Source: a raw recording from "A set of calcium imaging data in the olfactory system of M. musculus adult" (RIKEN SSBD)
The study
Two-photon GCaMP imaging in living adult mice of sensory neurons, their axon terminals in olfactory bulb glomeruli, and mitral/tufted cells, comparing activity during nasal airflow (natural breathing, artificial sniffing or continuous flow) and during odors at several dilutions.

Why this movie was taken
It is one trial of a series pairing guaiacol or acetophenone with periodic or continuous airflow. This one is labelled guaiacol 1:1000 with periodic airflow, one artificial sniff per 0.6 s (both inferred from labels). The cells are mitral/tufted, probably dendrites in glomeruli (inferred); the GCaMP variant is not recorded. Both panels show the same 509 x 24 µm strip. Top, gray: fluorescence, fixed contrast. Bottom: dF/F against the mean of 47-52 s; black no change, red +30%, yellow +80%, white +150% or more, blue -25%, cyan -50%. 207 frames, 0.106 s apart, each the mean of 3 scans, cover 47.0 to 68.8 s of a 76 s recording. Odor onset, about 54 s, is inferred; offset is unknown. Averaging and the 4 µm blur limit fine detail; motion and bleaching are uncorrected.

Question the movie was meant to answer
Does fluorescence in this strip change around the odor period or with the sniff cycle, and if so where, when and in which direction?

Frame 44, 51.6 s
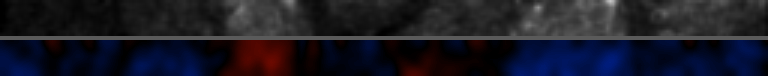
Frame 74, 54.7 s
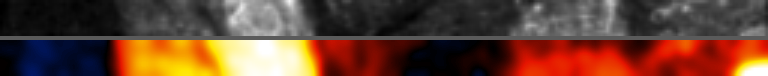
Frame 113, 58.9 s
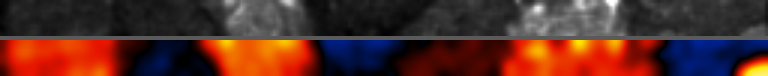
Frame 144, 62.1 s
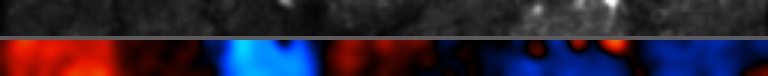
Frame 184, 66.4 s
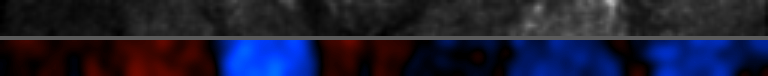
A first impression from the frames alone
One dim patch dips first, is then recruited late, and reverses its sniff phase only during odor. Seen: at 54.7 s, when the moderately bright glomerulus and its outer neighbour leap up, this patch is roughly 10% below its mean. By 55.0 s it begins to rise. From 55.7 to 60.7 s it is clearly raised in every sheet frame, and those frames fall near the troughs of the bright glomeruli. Its edge against the next tissue is abrupt, so it behaves as a separate unit. Earlier notes measured in-step cycling before odor and a lag of about 0.24 s during odor, but did not link the switch to an initial dip. Established: mitral and tufted cells can occupy different sniff phases, and inhibition can delay mitral cells. Inference: fast inhibition driven by the early glomeruli, or slow weak sensory input, may gate this patch so that it fires late in the sniff. A phase that switches with odor is harder to explain by fixed tissue motion.

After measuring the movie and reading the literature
One glomerulus answers guaiacol late in each sniff
In one strip of mouse smell centre, a dim patch that follows plain air puffs in step with its neighbours peaked after them in all 30 guaiacol sniffs measured over three trials, but in step with them in three trials of stronger acetophenone; its supposed first dip is only its normal low between puffs.

What could not be tested comes first. These movies have no sensory terminals, no drug, and no guaiacol and acetophenone at one dilution. The cause of the effect below is inference, and it was counted in one patch of what appears to be one animal.

The dim patch at the left end of the strip is a real unit with a late guaiacol response. The story of a dip followed by a reversal does not hold. On air pulses the patch cycles with its neighbours, lagging by 0.004-0.010 s. Its value at 54.7 s, -0.22, is shallower than all 11 pre-odor troughs; it looks low because its neighbours have already jumped. Under continuous airflow, where there is no trough, it does not dip. One measurement leans the other way: in three frames before the jump the patch runs 0.19-0.27 below its expected rhythm, but the repeat shows at most 0.13 against a residual scatter of 0.14.

Lateness repeats. In 3 of 3 guaiacol trials the first rise comes 0.21-0.30 s after the moderately bright glomerulus, and the patch peaks after it in 30 of 30 sniffs, by 0.12-0.29 s. Fitted lags are 0.201, 0.194 and 0.193 s, about 120 degrees. The delay is not constant: the first peak is only 0.12-0.13 s late in periodic trials, and behind the adjacent tissue the lag falls to 0.072 s under continuous airflow, where that tissue is itself late. With acetophenone, peaks agree within 0.08 s in 30 of 30 sniffs. Acetophenone was ten times less diluted and lies in a separate block of file numbers, so odorant and dilution are not separated.

Could processing produce this? Averaging three scans gives 0.106 s steps, which limit precision but apply to every patch alike. The excerpt covers all odor sniffs. In guaiacol trials sniff-locked motion is below 0.2 display pixels, and the patch never clips. Motion could not be measured in acetophenone trials. The delay is uniform inside the patch and stops at its border.

After guaiacol the patch stays raised at 7-9 s in 3 of 3 trials, while the moderately bright glomerulus is below baseline. Weak late cycling persists in the two periodic trials, apart from the last window of one.

Slow or weak sensory input is my preferred cause. Inhibition from early glomeruli remains possible, because the brightest glomerulus is excited by guaiacol and not by acetophenone. Hence 'cannot tell'.

Odorant-specific time courses within one glomerulus are already reported (PMC6597857; PMC8059884). The probable source paper is titled for phase coding of odor identity but was not opened. A second patch makes a similar switch under acetophenone. This is another example of a known kind.

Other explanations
1. Fast inhibition from early guaiacol glomeruli delays P: about 25%. For: N, B and G lead P; G is driven by guaiacol (odor mean +1.35 to +2.90) and not by acetophenone (-0.03 to -0.26); a deficit of 0.19-0.27 precedes the jump in Gua7; PMC6597857 proposes feedforward inhibition for long latencies. Against: no dip in Gua6; N and B are also early under acetophenone while P is prompt; P stays late in the tail with B and G below baseline in the periodic trials. That last point is weak, since N and G still cycle. Inhibition on a low baseline may be invisible.

2. Late recurrent or intraglomerular drive: about 10%. For: the tail. Untested.

3. Dilution, trial block or field shift rather than odorant: about 7% as the sole account. Not separable here; B and G under guaiacol 1:1000 are prompt, so dilution alone does not delay every glomerulus.

4. Motion, bleaching, clipping, averaging or display: about 2%. In guaiacol trials sniff-locked shift is 0.16-0.19 display pixels and P never clips. Registration failed in acetophenone trials because the activity pattern changed, so motion there is unmeasured.

5. Indicator kinetics: about 1%. The same patch is prompt for air and acetophenone.

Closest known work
Nearest, PMC6597857 (passages read): same, different odorants give different inhalation-triggered time courses within one glomerulus of sensory axons, and mitral/tufted cells add diversity; differs, other odorants and no airflow-evoked rhythm as in-patch reference. Left as new: only this patch's case, in step on air and late for guaiacol, with a late, seconds-long tail.

PMC8059884 (passages read): same, one glomerulus responds differently to different odorants, with slow rises and prolonged decay; differs, glutamate imaging.

PMC7378796 (passages read): same, sniff-locking without odor and odor-evoked phase shifts in putative mitral cells; differs, describes phase advance.

PMC6397951 (search result only): glomerulus-specific onset latencies in juxtaglomerular cells.

Iwata 2017: not opened.

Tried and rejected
Initial dip: compared with pre-odor troughs, an extrapolated sinusoid and the continuous-airflow trial; rejected, with the frame 70-72 deficit noted as contrary.

Full reversal: 116-144 degrees; rejected. Vector subtraction of the air component gives 0.25 s in periodic trials but 0.20 s in the continuous one, so it is not relied on.

Switch unique to P: rejected. Patch C (x 340-400) is in step on air and shifts +0.25 to +0.29 s in both periodic acetophenone trials.

A check's per-peak guaiacol means lost the first B peak to a window edge (-0.36 s); a check replaces them.

My earlier statement that right-hand tissue ignores acetophenone was wrong: R rises to +0.67 to +1.07 in the first second and the edge patch to +3.46 to +5.50. Only G fits. Neighbours as a group do not fall below baseline after guaiacol: in Gua6 at 7-9 s N is +0.05 and G -0.06.

